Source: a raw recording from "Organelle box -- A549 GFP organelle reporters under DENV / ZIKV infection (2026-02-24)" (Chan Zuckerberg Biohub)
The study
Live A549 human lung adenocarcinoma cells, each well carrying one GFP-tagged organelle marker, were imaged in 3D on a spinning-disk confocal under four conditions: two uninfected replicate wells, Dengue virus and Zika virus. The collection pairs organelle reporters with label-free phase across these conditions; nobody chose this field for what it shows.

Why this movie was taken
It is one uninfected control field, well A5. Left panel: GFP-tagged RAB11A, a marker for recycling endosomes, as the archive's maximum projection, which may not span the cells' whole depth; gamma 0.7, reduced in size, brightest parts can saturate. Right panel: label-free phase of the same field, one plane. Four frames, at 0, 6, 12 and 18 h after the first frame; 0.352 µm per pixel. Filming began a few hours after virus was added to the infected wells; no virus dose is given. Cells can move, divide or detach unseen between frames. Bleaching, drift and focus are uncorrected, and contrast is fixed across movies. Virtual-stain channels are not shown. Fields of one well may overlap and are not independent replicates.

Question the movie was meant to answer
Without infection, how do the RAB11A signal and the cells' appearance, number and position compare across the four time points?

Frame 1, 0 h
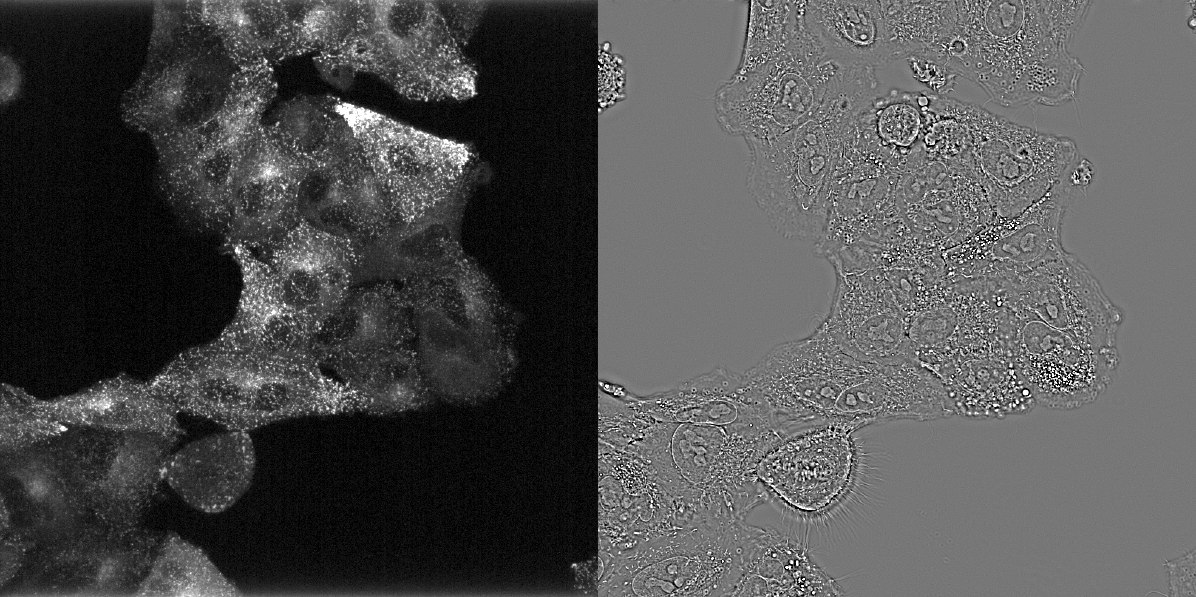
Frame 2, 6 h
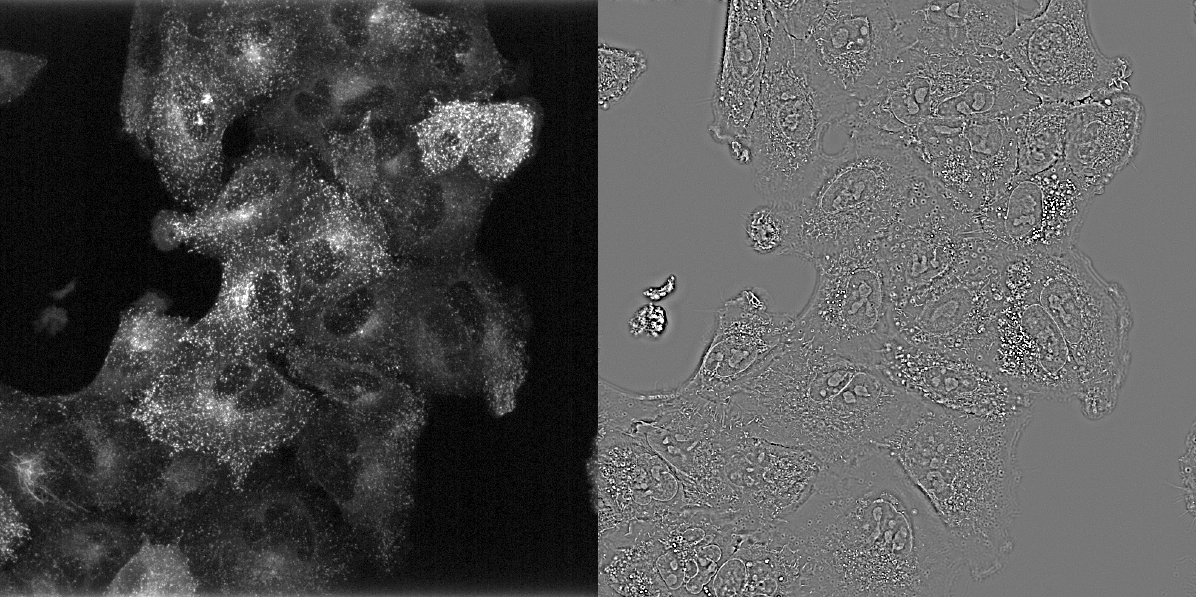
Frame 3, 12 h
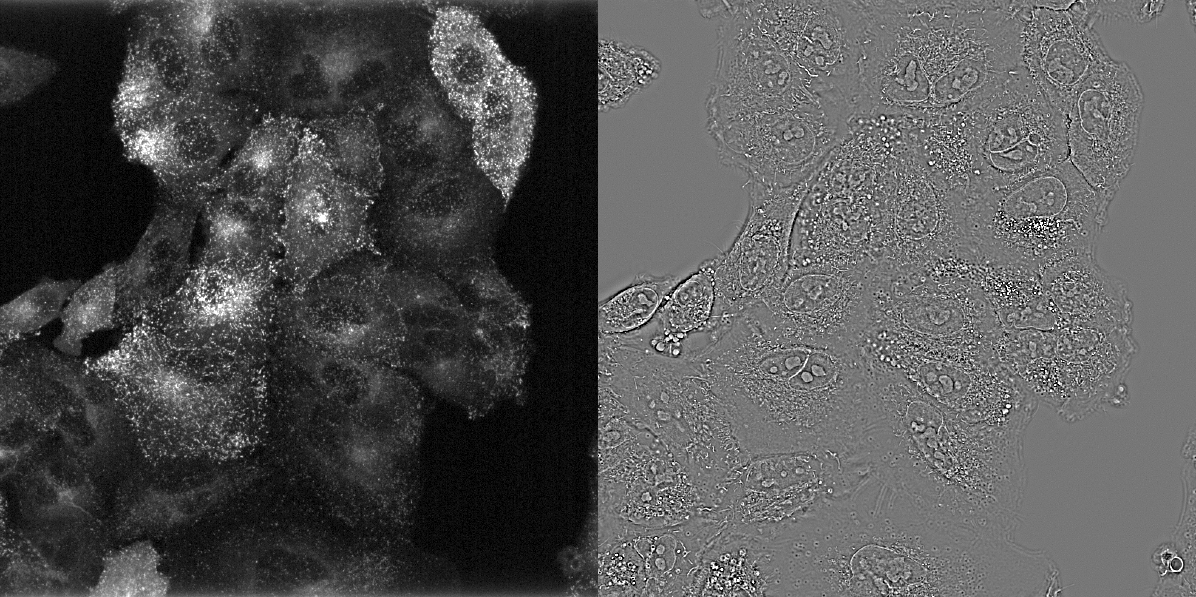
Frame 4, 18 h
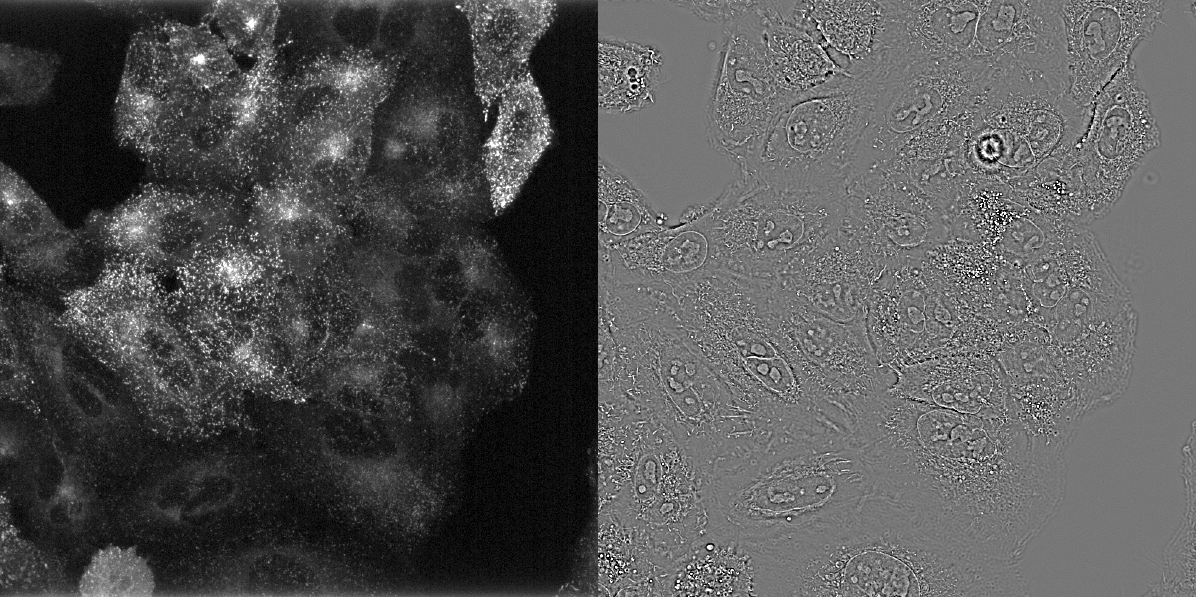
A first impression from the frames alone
RAB11A polarity toward a free edge is absent in the probable daughters. Seen: at 0 h one cell packs its brightest RAB11A into a free corner and edge. At 6 h two compact, similarly bright neighbours sit near that place, filled with puncta and without that edge bias. Earlier notes report their combined signal as within about 10% of the single cell's. Inference: division partitioned the label and reset endosome polarity. Recycling endosomes are known to be reorganised in mitosis, but the division was not seen and the gamma and saturation weaken the signal match.

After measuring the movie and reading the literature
Edge-gathered recycling endosomes even out, division or not
One bright cell with recycling endosomes crowded along its open edge was probably replaced six hours later by two daughters with little of that crowding, but one cell in another field lost a similar crowding while keeping its single nucleus, so division is not required for such a loss.

What could not be tested: the division was not seen, and there are no nuclear markers, z-stacks or matched dividing and non-dividing cells. Cause remains open; everything below rests on one family and one comparison cell.

At 0 h the brightest RAB11A cell crowds its signal along an edge facing a narrow gap. With the display gamma undone, its open rim is 1.67 times brighter than its contact rim, 1.49-1.67 across masks; saturation probably hides more. The first half of the observation is real.

At 6 h two compact bright cells lie nearby. Phase shows two nuclei with a boundary where one nucleus was seen, and the same vacuole-rich neighbour below. Daughters are likely (inference, about 90%). Summed signal is 10-25% lower depending on mask, yet the pair reads 36% higher at 12 h, so signal matching is weak support.

The bias clearly fell. Whether it is absent is undecided: the right cell's ratio is 1.00-1.43 over nine masks, and its centroid shift beats a shuffled control in six of nine. The left cell has no detected open edge, because the upper neighbour now abuts it, so an edge bias cannot be scored there; it is still slightly off-centre in eight of nine masks.

Is division needed? In uninfected1_3, same well, a cell begins with a protruding tip packed with RAB11A. One nucleus with the same nucleolar pattern is present at 0, 6 and 12 h. Its rim ratio falls from 1.71-2.25 to 1.06-1.31 and 0.98-1.29. So in one of one securely followed cell, comparable loss occurs without division. Against this reading, the control keeps a hotter spot than the pair (max/mean 1.85-2.06 versus 1.54-1.59), begins from a narrower shape, and was picked for its bright tip. Division could therefore add to the flattening. The control shows only that division is not necessary, not that it did nothing here, nor how often loss occurs.

Maximum projection could contribute: the diffuse floor shows the same edge ratio as the total (1.64 and 1.67), so thickness or blurred dense puncta may shape both bias and evenness. Six-hour sampling also means intermediate states are unknown.

The record does not discuss this, and no associated paper was found. The nearest opened work reports Rab25 endosomes at leading edges driving protrusion; mitotic reorganisation of the recycling machinery is also known. A before-and-after measurement across division was not found in print, but one family cannot supply it. I rate this as ordinary, transient edge accumulation that relaxes. Frequent imaging with a nuclear marker, comparing dividing and non-dividing cells whose edges stay open, would settle it.

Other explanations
1. Mitosis disperses RAB11A and resets polarity (reader): about 30% as main cause. For: probable division, even puncta and flatter signal in the daughters than in the non-dividing control. Against: division is not necessary (1 control cell); confounded with closure of the upper gap. Both may act. 2. Thickness, blur and maximum projection: about 15% as main cause. For: floor and total have the same F/C (1.64, 1.67); rounded material lies by the brightest corner; compact daughters are probably thicker and could look more even. Not excludable without z-stacks. 3. Pair came from elsewhere: about 5-10%. Right side empty at 0 h, but entry through the top edge or over 6 h cannot be excluded; the 36% rise in summed signal at 12 h weakens label matching. 4. Saturation lowers the parent's contrast, so cannot create the fall. 5. Bleaching cannot change a within-cell ratio; focus change is not excluded.

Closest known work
Nearest, PMC12227070 (opened, passages): Rab25, of the Rab11 family, distributes to the leading edge and its peripheral positioning drives protrusions. Same: recycling endosomes at protruding edges. Differs: Rab25, manipulated, no before/after division. PMC5739595 (opened, passages): A549, Rab11 effector RCP supports motility and wound-edge Golgi polarity; no RAB11A distribution across division. PMC3310825 (opened, passages): GFP-FIP3 moves from cytosol in metaphase to centrosome, furrow and midbody; no edge polarity in daughters. PMC8933627 (opened, passages): Rab11 endosomes and centrosomes in pre-abscission; no migration polarity. Left as new: only this single before/after description; no paper found measuring it.

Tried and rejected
Registration gave inconsistent shifts between channels; no drift correction used. First automatic split and free-space mask failed and its per-cell numbers are discarded. Automatic edge-hotspot list used only to choose cells, so the control was selected for a strong starting tip and some fall is expected from regression to the mean; the parent was selected the same way. Jittered masks weakened my earlier claim of a definite residual bias in the right daughter. The 12 h left-edge hotspot, the upper neighbour's bright corner, and seven hotspots in other movies seemed weaker or gone later but were not tracked securely and are not counted.

